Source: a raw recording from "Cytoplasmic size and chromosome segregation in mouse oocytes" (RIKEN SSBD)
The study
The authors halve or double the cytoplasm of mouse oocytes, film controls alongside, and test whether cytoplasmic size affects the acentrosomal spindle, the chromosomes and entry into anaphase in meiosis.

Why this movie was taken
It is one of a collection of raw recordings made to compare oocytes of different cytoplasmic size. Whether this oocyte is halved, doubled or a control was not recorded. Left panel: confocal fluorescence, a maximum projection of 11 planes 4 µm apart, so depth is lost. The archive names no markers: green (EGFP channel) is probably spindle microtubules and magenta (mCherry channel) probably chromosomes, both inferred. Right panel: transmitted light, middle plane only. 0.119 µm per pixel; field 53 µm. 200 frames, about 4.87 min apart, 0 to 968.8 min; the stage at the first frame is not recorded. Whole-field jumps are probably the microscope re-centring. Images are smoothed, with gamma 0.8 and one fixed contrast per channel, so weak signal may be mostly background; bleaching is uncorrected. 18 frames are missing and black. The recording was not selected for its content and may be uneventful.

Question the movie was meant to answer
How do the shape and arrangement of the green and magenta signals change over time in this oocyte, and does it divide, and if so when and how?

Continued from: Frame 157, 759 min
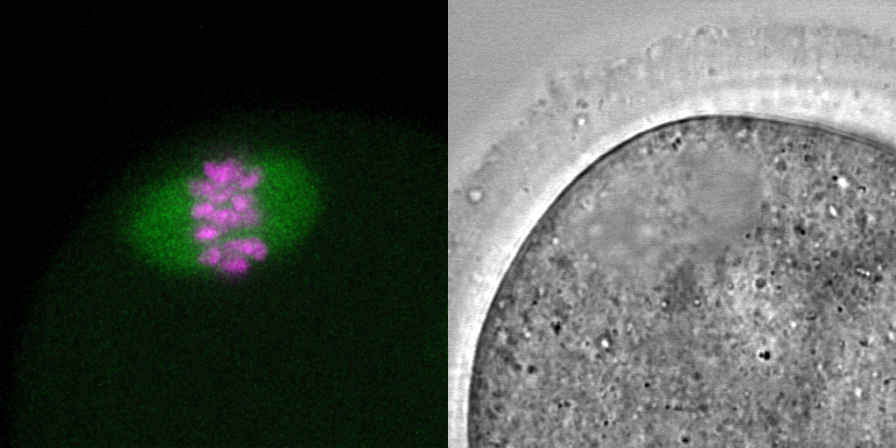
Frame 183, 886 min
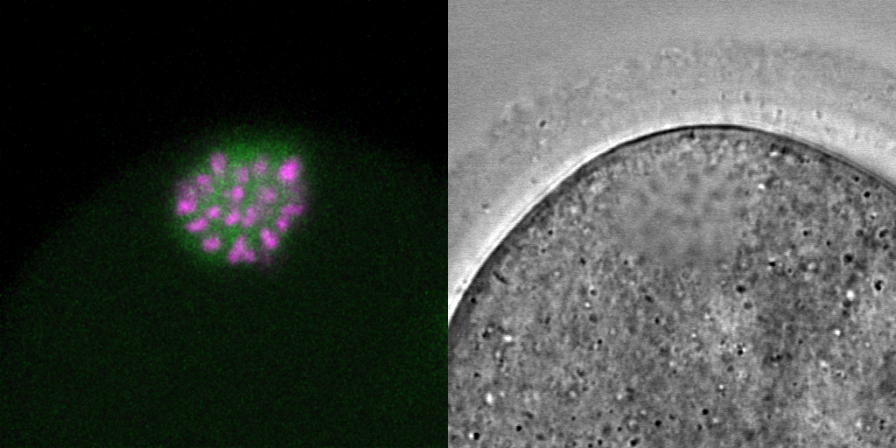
The oocyte is still holding metaphase II, and its spindle has turned from side view to nearly end-on. Through 842 min the barrel stays about 24 µm long, and at 779 min its dyads form the tightest plate yet, mostly about 4 µm thick. This confirms that the earlier looser arrays were mainly tilt.

Between 842 and 867 min the barrel shortens in projection to a round mass, and the dyads spread into a disc about 13–15 µm across. Since that matches the plate's earlier length, turning explains it better than lost alignment or anaphase. Granules rearrange too, so oocyte rolling probably contributes, though actin could turn the spindle itself. An end-on spindle here can still lie parallel to the nearby cortex.

Face-on, roughly twenty dyads can be resolved, close to the 20 expected after equal segregation, though overlap prevents an exact count. More than 3.5 hours without anaphase now strongly supports arrest, presumably with Emi2 restraining APC/C until fertilization.

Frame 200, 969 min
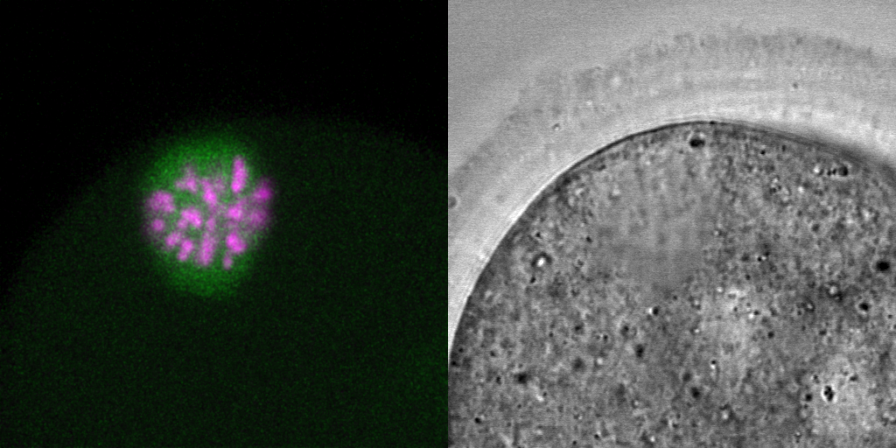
The oocyte ends the recording still in metaphase II, with its spindle rocking beneath the cortex. From end-on at 886 min, the barrel tips toward side view by 901 min, with two chromosome-poor caps about 22–24 µm apart, returns almost to end-on by 954 min, and is partly tilted again by 969 min. Its visible axis also swings by roughly 40°. The dyads keep a disc about 13–15 µm across, again roughly twenty when seen face-on at 954 min, so this is turning rather than scattering. Many are drawn out along the axis, consistent with sister kinetochores under tension and intact centromeric cohesion. Granules rearrange too, so oocyte rolling and actin-driven rotation cannot be separated.

No anaphase occurs for about five hours after the barrel formed, further supporting Emi2-maintained arrest without fertilization. This oocyte therefore divided once, asymmetrically, entering anaphase between 472 and 482 min. Its diameter near 70 µm lies at the edge of the normal mouse range of 70–80 µm (PMC4728387), where halving or doubling such a cell would give roughly 55–65 or 90–100 µm. A control is therefore likelier, but the group was not recorded.

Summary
This mouse oocyte left prophase arrest, completed meiosis I and stopped in metaphase II. Its germinal vesicle broke down at about 29–34 min, as CDK1 activation would predict. Microtubules assembled among the condensing chromosomes from about 50 min into an apolar ball by 83 min; one faint cytoplasmic patch, perhaps an MTOC, approached and apparently joined it by 204 min, while another stayed away. The ball lengthened from 234 min and became a broad-ended bipolar barrel by 258 min. A plate of bivalents was evident by 321 min, although one bivalent still lay off it at 350–355 min.

Anaphase I began between 472 and 482 min, 7.3–7.6 h after envelope breakdown, presumably once APC/C freed separase to cut arm cohesin. The spindle then lay nearly along the cortex, which bulged over both halves with a cleft between them. One bulge grew into the polar body, and the furrow squeezed the midzone. By 565 min the oocyte's half-spindle had come apart while its chromosomes stayed condensed.

Microtubules were increasing around these dyads again by 570 min and formed a barrel with an aligned band by 662–667 min. This spindle turned beneath the cortex without anaphase until 969 min, supporting arrest, probably through Emi2.

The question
The movie answers the question clearly for the main events and partly for their details. The probable microtubule signal goes from diffuse (0 min) to ball (83–219 min), bipolar barrel (258–472 min), anaphase spindle (482 min), constricted midzone (497–550 min), a weak mass in the oocyte (565 min) and a second barrel (667–969 min). The chromosomes go from perinucleolar chromatin to scattered bivalents, a plate (321–472 min), two sets 20 µm apart (482 min) and 30 µm apart (492 min), and a second plate (667–779 min), later seen tilted or end-on.

The oocyte divides once, asymmetrically, by polar body extrusion. Anaphase is caught in progress at 482 min; its exact onset falls in a missing time point, and abscission is supported by 599 min but not proven. Marker identities remain inferred, although both signals behave as expected. A diameter near 70 µm suggests a normal-sized oocyte, but its group was not recorded.

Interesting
1. The oocyte's half-spindle loses microtubules before the polar body's: from 516 to 565 min it falls from equal signal to about half. Two other oocytes in this dataset show the same imbalance late in telophase. The two compartments may differ in CDK1 or phosphatase activity, or in microtubule stabilizers. Confidence is moderate, because tilt and projection affect signal. 3D imaging with a CDK1 activity sensor would test this.

2. The microtubule ball nears the cortex (122–219 min) before any poles appear, so off-centring may not need a bipolar spindle. Confidence is low to moderate, because the oocyte may have turned. Full-volume tracking against the whole cell surface, with actin or formin-2 inhibition, would separate drift from rotation; a small starting offset might also bias the direction.

3. Polar body chromosomes stay condensed and keep microtubules around them, which shift from the old taper to both flanks (565–735 min). This small cytoplasm may support only a feeble second spindle, perhaps limited by tubulin or nucleators. Microtubules also surround polar body chromosomes in two other oocytes here, so confidence is moderate that such an array forms, but low on whether it is new growth or remnant. Photobleaching or plus-end imaging would tell, and polar bodies of different volumes would test scaling.

